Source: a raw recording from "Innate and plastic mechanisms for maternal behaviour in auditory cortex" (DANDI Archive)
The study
The authors imaged calcium in excitatory or inhibitory neurons of the auditory cortex of female mice while playing pure tones, recorded pup distress calls and calls morphed in tempo. They ask how much of the cortex's sensitivity to pup calls is innate, and how experience with pups and oxytocin shape it.

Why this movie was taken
It belongs to the set from pup-experienced virgin females, co-housed with a mother and litter. Excitatory neurons of the left auditory cortex were imaged in vivo by two-photon microscopy with a calcium indicator (type not recorded); a cell brightens as calcium rises with firing. Prototypical calls (with the most common interval between syllables) and non-prototypical calls were played, but sound times are not stored. One grey panel; 232 frames about 0.26 s apart, 0 to 59.14 s, excerpted from raw frames 112-345 of 1220. Each frame is a centred running mean of 3 frames (0.8 s), lightly smoothed, with one fixed contrast (gamma 0.7). Motion and bleaching are uncorrected, so tissue movement or focus shifts can also change brightness. Scale not recorded; the picture may be rotated or mirrored.

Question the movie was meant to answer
Do excitatory neurons in this field change in brightness during the recording, and if so which ones, when, and together or separately?

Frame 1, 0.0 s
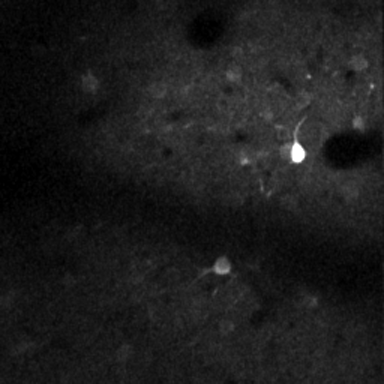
Excitatory neurons of the left auditory cortex are being filmed in a living mouse that learned about pups by living with a mother and litter. When synaptic input makes such a neuron spike, voltage-gated channels admit calcium, the indicator brightens, and pumps and buffers then return the cell to baseline over one to several seconds, depending on the indicator and the number of spikes. Call tempo is the variable: in other work, left auditory cortex gives time-locked responses to pup calls in mothers and experienced virgins but not in naive virgins, a change that oxytocin promotes [PMC13321355]. Sound times are missing here, so no brightening can be tied to a particular call.

At the start most of the network looks quiet: a handful of somata barely rise above the neuropil, the mesh of fine dendrites and axons. One pear-shaped neuron, with a tapering process that is probably its apical dendrite, is far brighter than the rest. It may hold high calcium or simply carry much indicator; a single frame cannot separate these, and its soma is clipped at this contrast, so further rises there would be hidden. A second neuron, with its own dendrite, is moderately bright and has range to show change. The unlabelled oval voids are probably blood vessels, and the broad dim band is likely the shadow of a vessel nearer the surface.

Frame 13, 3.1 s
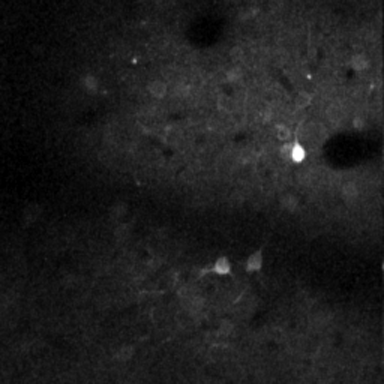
Several excitatory neurons here are activated within about a second of each other. Beside the moderately bright neuron, a cell barely visible at the start rises almost fourfold between 2.0 and 3.1 s, and a tapering process that is probably its apical dendrite lights with it. Its neighbour, after declining until about 2.3 s, climbs by roughly a third over the last half second. Near the brightest neuron a third cell brightens as a ring, as expected if the indicator fills the cytoplasm but is kept out of the nucleus. A bright punctum elsewhere, probably a dendrite or axon cut end-on, flares over the same second. Spikes admitting calcium explain these fast rises, and their nearness in time could reflect shared input, either a sound or ongoing cortical activity.

Other cells keep their own timing: a dim soma nearer the vessel shadow nearly doubles by 1.3 s and has lost most of that rise by 2 s, and a second punctum peaks near 2 s.

The brightest neuron's dendrite fades and partly recovers while its soma stays clipped, which fits a changing calcium level. Capillaries and resting somata hold their positions and outlines, so a change of focus is a poor explanation.

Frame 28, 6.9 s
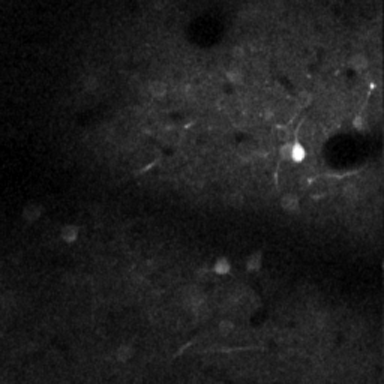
Calcium is entering dendrites and somata at several places in the network, and the earlier bursts are being cleared. A short dendrite or axon segment lights by 5.1 s; then, between about 5.9 and 6.9 s, a long process beside the large vessel roughly doubles, another below the brightest neuron lights, long processes appear far across the vessel shadow, and a punctum above the large vessel rises about fourfold. Such thin branches can belong to active neurons whose cell bodies lie above or below the imaged plane. A small round soma across the shadow starts to rise at about 6.7 s, so this looks like a loosely shared wave of activity.

The tapering cell falls to half its peak within about 1.3 s, its dendrite with it, as calcium clearance predicts, with a small second bump near 6.1 s. The two puncta bright at 3.1 s fade over two to three seconds, and the moderately bright neuron peaks near 3.6 s before declining, its side dendrite with it.

Tissue movement in depth would change many structures at once, but the capillaries and the dim resting somata between these processes keep the same outlines throughout. The exchange of bright structures is therefore better explained by different cells taking turns to fire.

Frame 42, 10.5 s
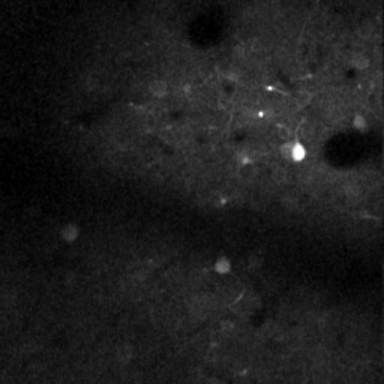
Several excitatory neurons fire within about a second, the clearest shared activation so far. The small round neuron across the vessel shadow rises roughly eight- to tenfold from about 6.7 s to a peak near 8.2 s, then loses about half of that by 10.2 s. The neuron beside the large vessel triples between 6.1 and 8.2 s, with thin dendrites lit above its soma. The punctum joined to it by a fine process, probably one of those dendrites, peaks near 7.2 s and fades first, as expected because thin branches usually clear calcium faster. The moderately bright neuron gains about half its signal to a peak at 7.9 s, and the brightest neuron's apical dendrite peaks near 8.2 s. Common synaptic input would bring such separate cells up together; whether a sound drove it cannot be told.

The fast rises and slower falls are what spiking followed by clearance predicts, and capillaries and resting somata stay as they were, so a change of depth is unlikely.

Two bright puncta, probably processes cut end-on, follow their own course. One, trailing a thin process, flares at 7.7 s and more strongly at 10.2 s; the other appears from about 10.2 s. The tapering cell returns to near invisibility, its burst finished.

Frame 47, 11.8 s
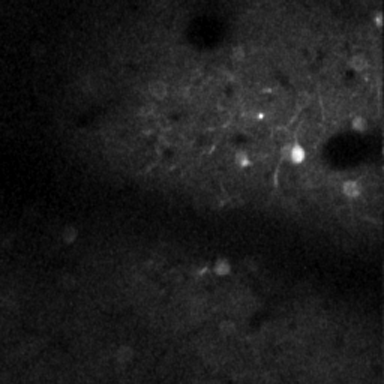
Three excitatory neurons fire in quick succession. The neuron between the brightest cell and the vessel shadow goes first, rising four- to fivefold between 10.2 and 11.0 s, brightest at one pole where a dendrite probably joins, then falling by 11.8 s. A cell at the field's edge rises about fourfold from 10.8 to 11.3 s. Below the large vessel, a barely visible soma doubles after 11.3 s and is clear, with a mottled, partly ring-like outline, by 11.8 s, as expected if calcium rises in cytoplasm around a nucleus that excludes the indicator. The staggered onsets suggest either separate inputs or one wave reaching the cells at different times.

Thin processes take part too: a long dendrite strengthens near 11.0 s and fades, and a process below the brightest neuron, possibly one of its basal dendrites, brightens from 11.5 s. The trailing punctum and the small round soma across the vessel shadow dim as their earlier calcium is cleared.

The brightest neuron's soma drops below clipping and shows internal shading, its apical dendrite weakening too. Its outline and the capillaries around it do not change, so falling calcium is the better reading; part of its brightness was therefore activity, not only indicator content.

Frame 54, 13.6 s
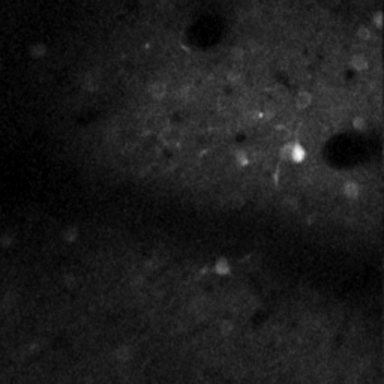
A second wave of activity passes through the network, mostly in dendrites. Around 11.8-12.5 s, a slanting process above the brightest neuron doubles, the process below that neuron peaks, fine segments light elsewhere, and the neuron just below the vessel shadow and the one beside the large vessel make small rises. The brightest soma also gains about a tenth near 12.3 s before falling again. Several branches lighting together could mean shared input, or a few active neurons sending many branches through the plane.

The dim ring-shaped soma at the far end of the slanting process was already there and barely changes as the process fades by 13.3 s, so the process may belong to another cell. The steady ring also argues against the plane sliding from dendrite into cell body.

A faint soma near the dim edge of the field rises several-fold from 11.8 s to a peak near 13.1 s, slower than most onsets here but clearly above its resting level. The neuron below the large vessel peaks near 12.3 s and has lost about half its rise by 13.3-13.6 s, and the neuron between the brightest cell and the shadow keeps fading. Both declines fit calcium clearance after a burst.

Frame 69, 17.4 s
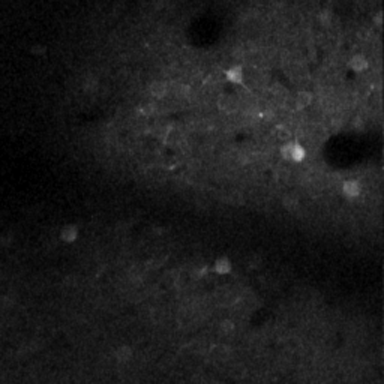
One excitatory neuron near the smaller vessel fires a clear burst. A faint soma through 15.4 s, it brightens nearly threefold by about 16.6 s with several thin processes lit, and is slightly dimmer by 17.4 s. Calcium entering soma and dendrites together gives this fast rise and slower fall. Somata close by show no matching jump, so the event is individual at its start.

Before it, activity runs mainly in dendrites. A long process crosses the field near 14.8 s, a punctum flares again from about 14.3 s, and a short process beside the neuron just below the vessel shadow more than doubles at 14.8 s while that soma hardly changes. It is either a local dendritic event or a branch of another cell. The small round neuron across the shadow makes a modest rise near 15.1 s.

The brightest neuron loses intensity steadily, as slow calcium clearance would produce, while its left neighbour stays constant and only looks fuller by contrast. By 17.4 s the neuron below the large vessel rises again, nearly doubling, and the round neuron across the shadow begins another rise. Capillaries and resting somata remain unchanged, so these are best read as separate firing events.

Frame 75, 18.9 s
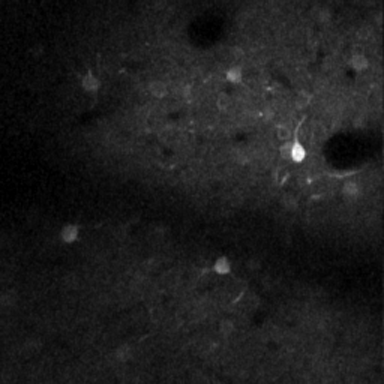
Several excitatory neurons become active together, ending with the brightest one. The small round neuron across the vessel shadow climbs about 2.5-fold from 17.2 to 18.7 s, and the neuron just below the shadow gains more than half its signal over the same time. A dim neuron on the far side of the field then rises about twofold from 18.4 s with fine processes lit. The long dendrite beside the large vessel doubles again at 18.4-18.7 s, along the same course it showed near 6.5 s, so one branch has been reactivated.

The brightest neuron joins last, jumping from 18.7 to 18.9 s, soma and apical dendrite together, after several seconds of decline. Calcium entering the whole cell during a strong burst explains this. Its left neighbour, the ring-shaped soma's position and the capillaries around it do not change enough to suggest a new level of tissue. Shared excitation, from a sound or from cortical activity itself, is a reasonable reading of this second of the movie.

The neuron near the smaller vessel fades slowly after its burst and loses its thin processes first, as faster clearance from fine branches predicts. The one below the large vessel declines too.

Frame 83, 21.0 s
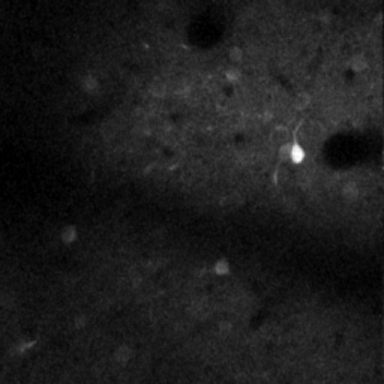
The brightest excitatory neuron sustains high calcium for a second or more. Its soma fills to clipping by 19.2-19.5 s and stays there past 20.2 s, then softens slightly by 20.7-21.0 s, while its apical dendrite is strongest near 19.5 s and thins afterwards. Prolonged spiking, with calcium cleared faster from the thin dendrite than from the soma, fits this. Its left neighbour stays constant throughout, so the tissue has not slid to another level here.

The wave that accompanied this cell's burst is now subsiding. Processes below the large vessel disappear by 20.0 s, both neurons across and just below the vessel shadow dim, and the far dim neuron falls by about half in a second after its peak at 19.2 s. These are the declines expected as calcium is pumped out, and the neuron near the smaller vessel continues its own decay from an earlier burst.

Near the field's far corner a new cell or thick process fires by itself, rising more than threefold from 19.7 to 20.5 s and fading by 21 s. From 20.7 s the process below the brightest neuron lights again. If it is one of that cell's basal dendrites, it marks the start of another burst.

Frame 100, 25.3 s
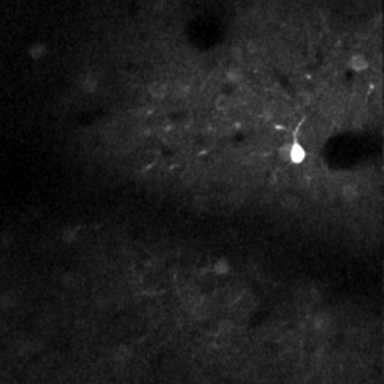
The brightest excitatory neuron fires repeatedly. Its apical dendrite nearly doubles to a peak near 22.0 s as the soma refills to clipping, weakens by 23.6-24.1 s, and rises again by 25.3 s with the soma again clipped. Bursts that each admit calcium into soma and dendrite, followed by clearance, give this pattern. The process below it peaks near 21.5 s and could be a basal dendrite of the same cell, though its later, smaller rise does not match the apical one exactly. Its left neighbour stays constant, so neither a depth shift nor a response shared with that cell is likely.

Around 24-25 s activity spreads. Two short, roughly parallel segments light together, as they did near 21 s, probably branches of one neuron. A bright segment above the brightest cell's neighbour appears, a soma near the dim edge of the field rises about threefold, and another beyond the large vessel at the opposite edge gains about half its signal. With the capillaries unmoved, these near-simultaneous rises suggest loosely shared input.

Meanwhile the small round soma across the vessel shadow returns to its resting level while fine processes around it light. The neuron near the smaller vessel finishes its decay without firing again.

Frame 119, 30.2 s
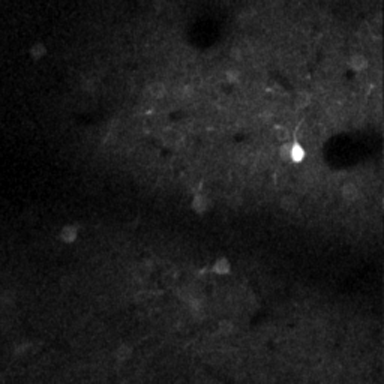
An excitatory neuron at the upper edge of the vessel shadow fires a burst. Nearly invisible at 25.3 s, its soma appears by 26.1 s and rises more than threefold to a peak near 27 s, when several thin dendrites radiate from it. Most dendrites are gone by 27.6 s, while the soma dims more slowly through 29.4 s and stays well above its resting level. Thin dendrites, with more membrane for their volume, generally clear calcium faster than somata, so a burst explains this order without any change of depth; the capillaries and dim somata nearby are unmoved.

Other cells take their own turns. The cell or thick process in the field's far corner fires again from 27.4 s. Across the shadow, the small round soma triples between 27.6 and 28.7 s, replacing the fine processes lit there before, and then decays slowly. The brightest neuron stays clipped; its apical dendrite peaks near 25.6 s and again, more weakly, near 28.7 s, when the process below it also flares.

By 30.2 s the neuron just below the shadow is rising, about half again brighter in half a second, with its side process lit, the start of another burst. Most onsets in this interval are separated by a second or more, so activity here looks individual.

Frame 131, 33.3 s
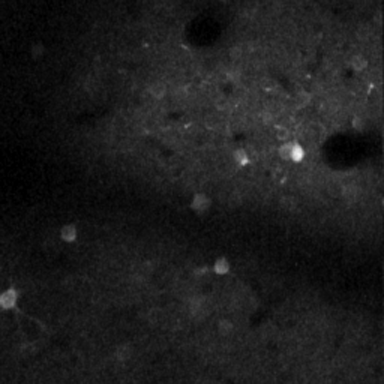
Activity comes in two steps. First, the neuron just below the vessel shadow completes its burst, nearly tripling between 29.7 and 31.2 s with its side process, which then fades faster than the soma, as calcium in a thin branch should. The neuron at the shadow's upper edge fires again at the same time, gaining about half its signal by 30.7-31.2 s with dendrites lit once more. Two neighbouring cells across the shadow thus rise together.

Then, within about half a second of 32.8 s, three somata rise: a neuron at the field's edge that had been silent brightens about sixfold by 33.3 s with several dendrites, the neuron between the brightest cell and the shadow rises more than twofold, strongest at one pole where a dendrite may join it, and the small round neuron across the shadow gains again. Spikes admitting calcium to soma and dendrites explain the speed, and the unmoved capillaries make depth change unlikely. Such coincident onsets point to shared excitation, whether or not a call was playing.

The brightest neuron, in contrast, loses its apical dendrite and drops below clipping from about 31 s. Its left neighbour stays constant, so calcium clearance after long activity is the simplest reason.

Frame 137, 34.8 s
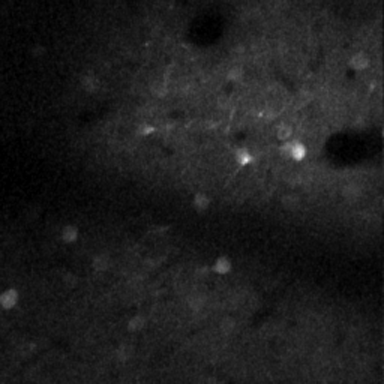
The excitatory neuron between the brightest cell and the vessel shadow fires a second burst just as the tissue begins to move. After a partial decline, its soma gains about half again from 33.8 to 34.8 s, strongest at the pole that was already bright, as thin dendrites come into view. A second bright structure, farther along the field, more than doubles from 34.3 to 34.8 s, and a process appears between them. That could be co-activation, but from about 34.6 s the capillary pattern starts to change and the vessels shift slightly, so part of the process detail may come from movement.

Before that, the tissue is steady and the changes are physiological. The edge neuron peaks near 33.8 s and then dims, its dendrites fading by about 34.1 s ahead of its soma, as faster calcium clearance from thin branches predicts. The brightest neuron keeps losing signal, continuing the decline it began near 31 s, and looks rounder as its dendrite disappears; its left neighbour is unchanged until the movement begins.

Ring-shaped somata below the brightest neuron come into view around 34.1-34.3 s and are lost by 34.8 s. A brief calcium rise or a momentary change of level could each explain them.

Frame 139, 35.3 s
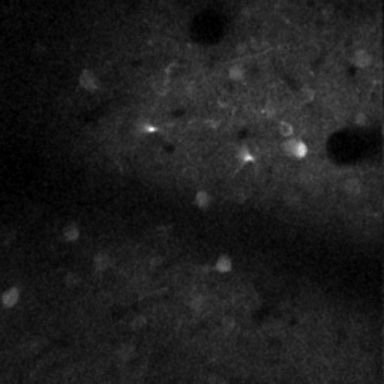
The tissue is clearly moving, and most of this half second is probably the plane crossing new levels of the same excitatory neurons. Somata on both sides of the vessel shadow and the vessels themselves shift together by a small, similar amount, so the movement is partly sideways. Depth changes too: the brightest neuron narrows while its left neighbour fills in, the ring-shaped soma above them sharpens, and a long thin process appears nearer the smaller vessel as a short one fades.

The firing candidate near the shadow loses much of its rounded soma but keeps its bright pole and a thin dendrite. Calcium clearance should dim the cell without paring it down this way, so a plane sliding toward the dendrite's base fits better. The bright structure farther along the field intensifies steadily into a compact spot, which could be calcium entry or a process coming into focus. With one cell shrinking as the other brightens, the co-activation suggested at 34.8 s is now weaker.

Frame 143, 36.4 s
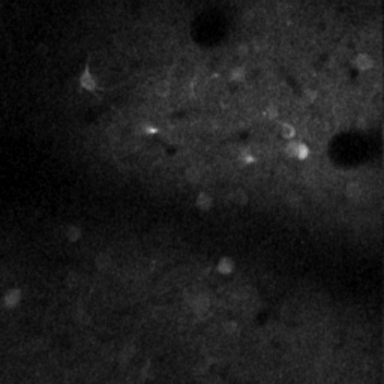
An excitatory neuron beyond the compact bright spot, at the dim side of the field, is the only cell that clearly gains signal. Its rounded soma acquires a thin, probably apical dendrite by 35.6-35.8 s, then basal processes, and by 36.4 s it is about three times as bright as at 34.8 s and sharply outlined. Calcium entering soma and dendrites during spiking could do this, but the tissue has just shifted and the cell's shape sharpens as it brightens, so a plane now nearer its centre probably contributes.

Most other labelled cells dim. The neuron between the brightest cell and the shadow and the compact spot had both risen within the previous two seconds; the former falls at about the rate it did after its burst at 11 s, when the tissue was steady. Calcium clearance therefore explains much of this common decline. The brightest neuron, fading since about 31 s, falls faster now, so movement may add to its loss.

Movement is plain in other structures: the long process near the smaller vessel vanishes, and the ring-shaped soma widens into an open loop around its dark, probably nuclear, interior. The decline alone is not evidence of co-activation.

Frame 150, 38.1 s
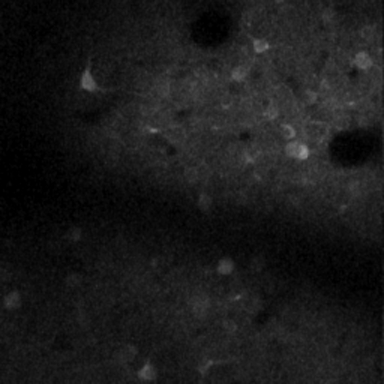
An excitatory neuron just beneath the smaller vessel is the clearest firing event in this interval. It is not evident at 36.9 s, but by 37.4 s its angular soma has a bright rim and several thin dendrites, and by 37.6 s it is about two and a half times its resting brightness, one dendrite traceable well away from the soma. By 38.1 s the dendrites have mostly gone and the soma is only dimmer. A burst, with calcium clearing faster from dendrites than from the soma, fits this order. It is a different cell from the one near this vessel that fired at 16.1 s; that soma lies close by and holds nearly steady, so the rise is individual.

The tissue is still displaced and the plane is probably moving too. An angular soma and a branched process strengthen at the far edge across the vessel shadow by 37.4 s, and short segments appear beside the large vessel from 37.6 s. The brightest neuron fades to a shaded, rim-bright profile almost matched by its left neighbour, while the ring-shaped soma becomes an arc. The compact spot and the neuron between the brightest cell and the shadow keep fading, as cleared calcium would. Shared firing is not established.

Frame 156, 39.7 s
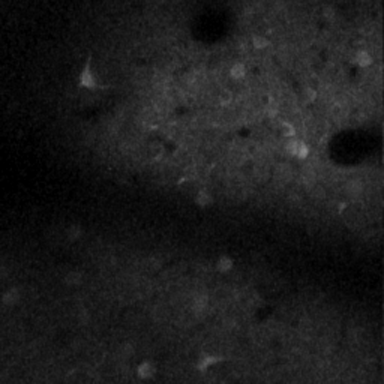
The excitatory neuron at the far edge across the vessel shadow, seen earlier only as a branched process, is the best firing candidate here. Its branch point and processes brighten from 38.4 s to a peak near 38.9-39.2 s, then dim by 39.7 s, while the angular soma beside it gains nothing. A burst followed by calcium clearance fits this rise and fall, but that neighbour also becomes rounder and loses its side process, so a change of depth could carry one cell into view as the other loses its processes.

The candidate beside the smaller vessel fades mostly by 38.9 s and then holds as a dim soma, consistent with the suggested burst but not proof of it. Elsewhere movement probably dominates: the neuron at the dim side narrows as its apical and basal processes become clearer, a short segment appears at the shadow's edge from 38.9 s, and somata shift slightly together. The brightest neuron and its neighbour keep dimming and changing outline, with no shared rise.

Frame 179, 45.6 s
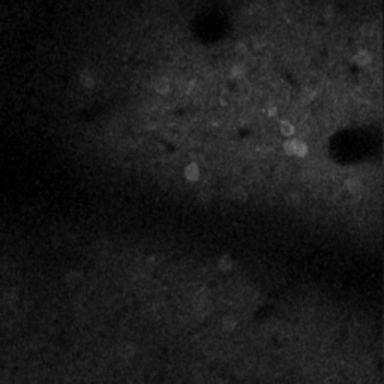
The tissue settles, and one excitatory neuron clears its calcium as another fires. The plane appears to come part of the way back near 41 s: the branched process seen at 39.7 s and its angular neighbour vanish together by 41.7 s, which weakens that firing candidate, and the capillary pattern is steady afterwards. From then on, brightness changes are easier to read as physiology.

The neuron at the dim side loses its apical and basal processes first, rounds up by 42.5 s and fades smoothly to a faint ring by 45.6 s. Thin branches clear calcium before the soma, so recovery from its earlier activity fits, although the move near 41 s may have removed some of its processes.

A soma just above the shadow's upper edge appears in two steps. It comes faintly into view around 40-41 s, while the plane is still moving, and holds a level until about 43.3 s. It then brightens by about half within roughly half a second, a thin, probably apical dendrite lighting with it, and starts to fade by 45.6 s. That second step looks like a burst. A punctum flares near 42.5 s alone, and the once-brightest neuron now nearly matches its neighbour, so no group response is evident.

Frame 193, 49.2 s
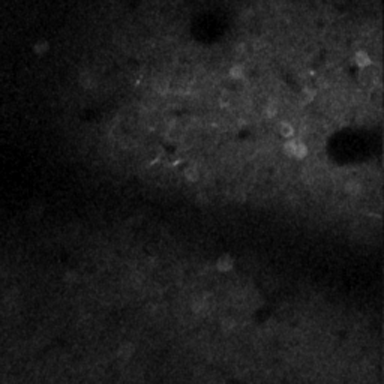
The neuron just above the shadow's upper edge is recovering from its burst near 44 s. Its soma dims from 45.6 s, shows a ring with a darker, probably nuclear, centre by about 46.9 s, and by about 48 s is back at the level it held before that burst, where it stays. The rise took about half a second and the fall about four, the asymmetry expected of spiking followed by calcium clearance, and the capillary pattern is steady, so it has not left the focal plane.

A small wave of activity follows. Beside that cell, two short, roughly parallel dendrite or axon segments brighten together from 47.6-48.1 s and persist at 49.2 s. The same pair lit together near 24 s, so they are probably two branches of one neuron whose soma lies outside the plane. Over the same second a soma near the dim edge of the field rises about threefold, and the neuron near the opposite edge, beyond the large vessel, gains about half its signal and looks more angular. These onsets lie within about half a second of each other, so loosely shared input is possible, though few cells take part.

The once-brightest neuron and its neighbour show no transient, only a clearer cleft between them.

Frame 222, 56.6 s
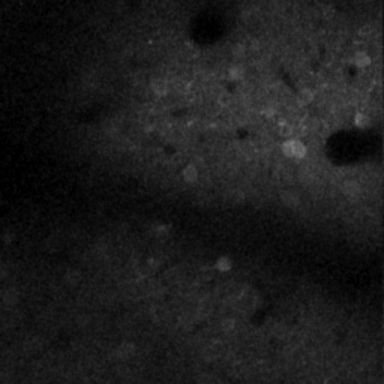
The excitatory neuron just below the vessel shadow fires a clear burst, as it did near 31 s. Dim at 49.2 s, it is about two and a half to three times brighter by 50.4 s, its side process lit with it, then loses half of that within about two seconds and fades slowly, still somewhat above its starting level at 55-56 s. Calcium enters soma and dendrite together and is then pumped out, which explains the fast rise and slow fall. At the peak the soma shows a bright rim around a darker, probably nuclear, centre, as expected if the rise is cytoplasmic. Its position and outline hold. Continued low-rate spiking or a slow indicator could stretch the tail.

It fires just after the small wave at 48 s. The somata near the two edges are near their peaks at 49.4-50 s and then decline, and the two parallel segments fade by 51.7 s. The neuron above the shadow's upper edge makes a modest rise to about 51.7 s.

Later events are sparse. A faint soma just across the shadow brightens from about 53.8 s, peaks near 55.6 s and begins to fade. The ring-shaped soma breaks up as the tissue moves slightly. By 56.6 s the soma beside the large vessel has doubled from a flat baseline, the start of a burst.

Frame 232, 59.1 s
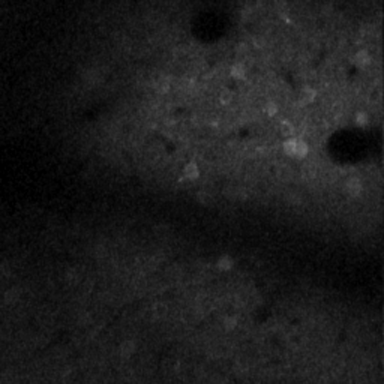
The excitatory neuron beside the large vessel fires a burst, the same cell that fired near 8 s. Already doubled at 56.6 s, it reaches about four times its resting level by 57.1 s with thin dendrites lit above it, and stays bright at 57.3 s. The dendrites are largely gone by 57.9 s, while the soma dims more slowly to about twice its baseline by 59.1 s. That order fits calcium entering throughout the cell and clearing faster from thin dendrites. Soma and dendrites lay the same way in the earlier burst, so the same neuron is being recruited again after a long silence.

A punctum and a short segment near the smaller vessel light in the same second, so a few processes may share the input, but no other soma makes a comparable jump. The once-brightest pair shows no matching transient, and the neuron below the shadow is only finishing its decay, with a small bump near 58 s.

Slight movement probably still contributes: the broken ring above that pair becomes a curved process. The neuron above the shadow's upper edge becomes angular and gains a short process from 58.4 s as its signal begins to rise, perhaps another burst. Without sound times, none of these events can be tied to a call.

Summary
Excitatory neurons of the auditory cortex turn sound-driven and other synaptic input into spikes. Each burst admits calcium into soma and dendrites, the indicator brightens, and the cell then clears the calcium. Over this minute at least fifteen neurons brighten strongly, typically two- to tenfold, rising in about a second and losing half of that in one to two seconds, with thin dendrites often fading before the soma. Many fire more than once: the neuron just below the vessel shadow peaks near 3.6, 7.9, 18.4, 31.2 and 50.4 s, and the neuron beside the large vessel near 8 and 57 s. The brightest neuron stays near maximum for much of the first 30 s, fades by 17 s, fires again at 18.7 s, and declines from about 31 s.

For the first 34 s the tissue is nearly still: capillaries and resting somata keep their places and outlines while active cells come and go, so firing, not focus, explains most changes. Around 35 s somata and vessels shift together by under a third of a soma's width, with some change of depth that partly reverses near 41 s and leaves a lasting displacement. Only changes between about 34.6 and 41 s are seriously confounded by movement.

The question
Yes. Many excitatory neurons change in brightness, and in most the time course is that of firing. Clear single-cell bursts include the neuron across the vessel shadow (8.2, 18.7, 28.7 and 33.5 s), the neuron between the brightest cell and the shadow (11.0, 33.3 and 35 s), those below the large vessel (12 and 17.4 s), near the smaller vessel (16.6 s), at the shadow's upper edge (27 and 31 s) and at the field's edge (33.8 s), besides those above. They fire partly separately and partly together. Onsets in different cells and dendrites cluster within about a second more than independent timing predicts, in loose waves near 6.5-8, 11-12.5, 17-18.5 and 24-25 s. Membership changes from wave to wave, and some dendrites may belong to the same neuron, so the number of cells per wave is uncertain. After about 41 s activity is sparser. Without sound times, responses to calls or tempo cannot be judged.

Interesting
1. Cells and dendrites rise in loose waves several seconds apart, each with a different mix. Calls could drive them, or the cortex could produce them spontaneously. I am fairly sure of the clustering in the first 34 s and only guessing at its cause. The stored sound times, or silent blocks in the same field, would separate these.

2. One neuron is far brighter than its neighbours for about 30 s, then settles near its left neighbour's level. In another recording of this field the cell at that position starts similarly low and jumps to a long plateau. Prolonged high activity is therefore more likely than excess indicator, though the shift at 35 s speeded its last decline. Cell-attached recording during imaging would test this.

3. Onsets become about half as frequent after the displacement near 35 s. The mouse may have moved or changed state; in other work locomotion suppresses auditory cortical responses on average [PMC10499203]. I am confident of the shift, less so of the drop, because a new depth may hide some active cells. Body video, pupil tracking and motion-corrected volumetric imaging could link movement, state and firing.

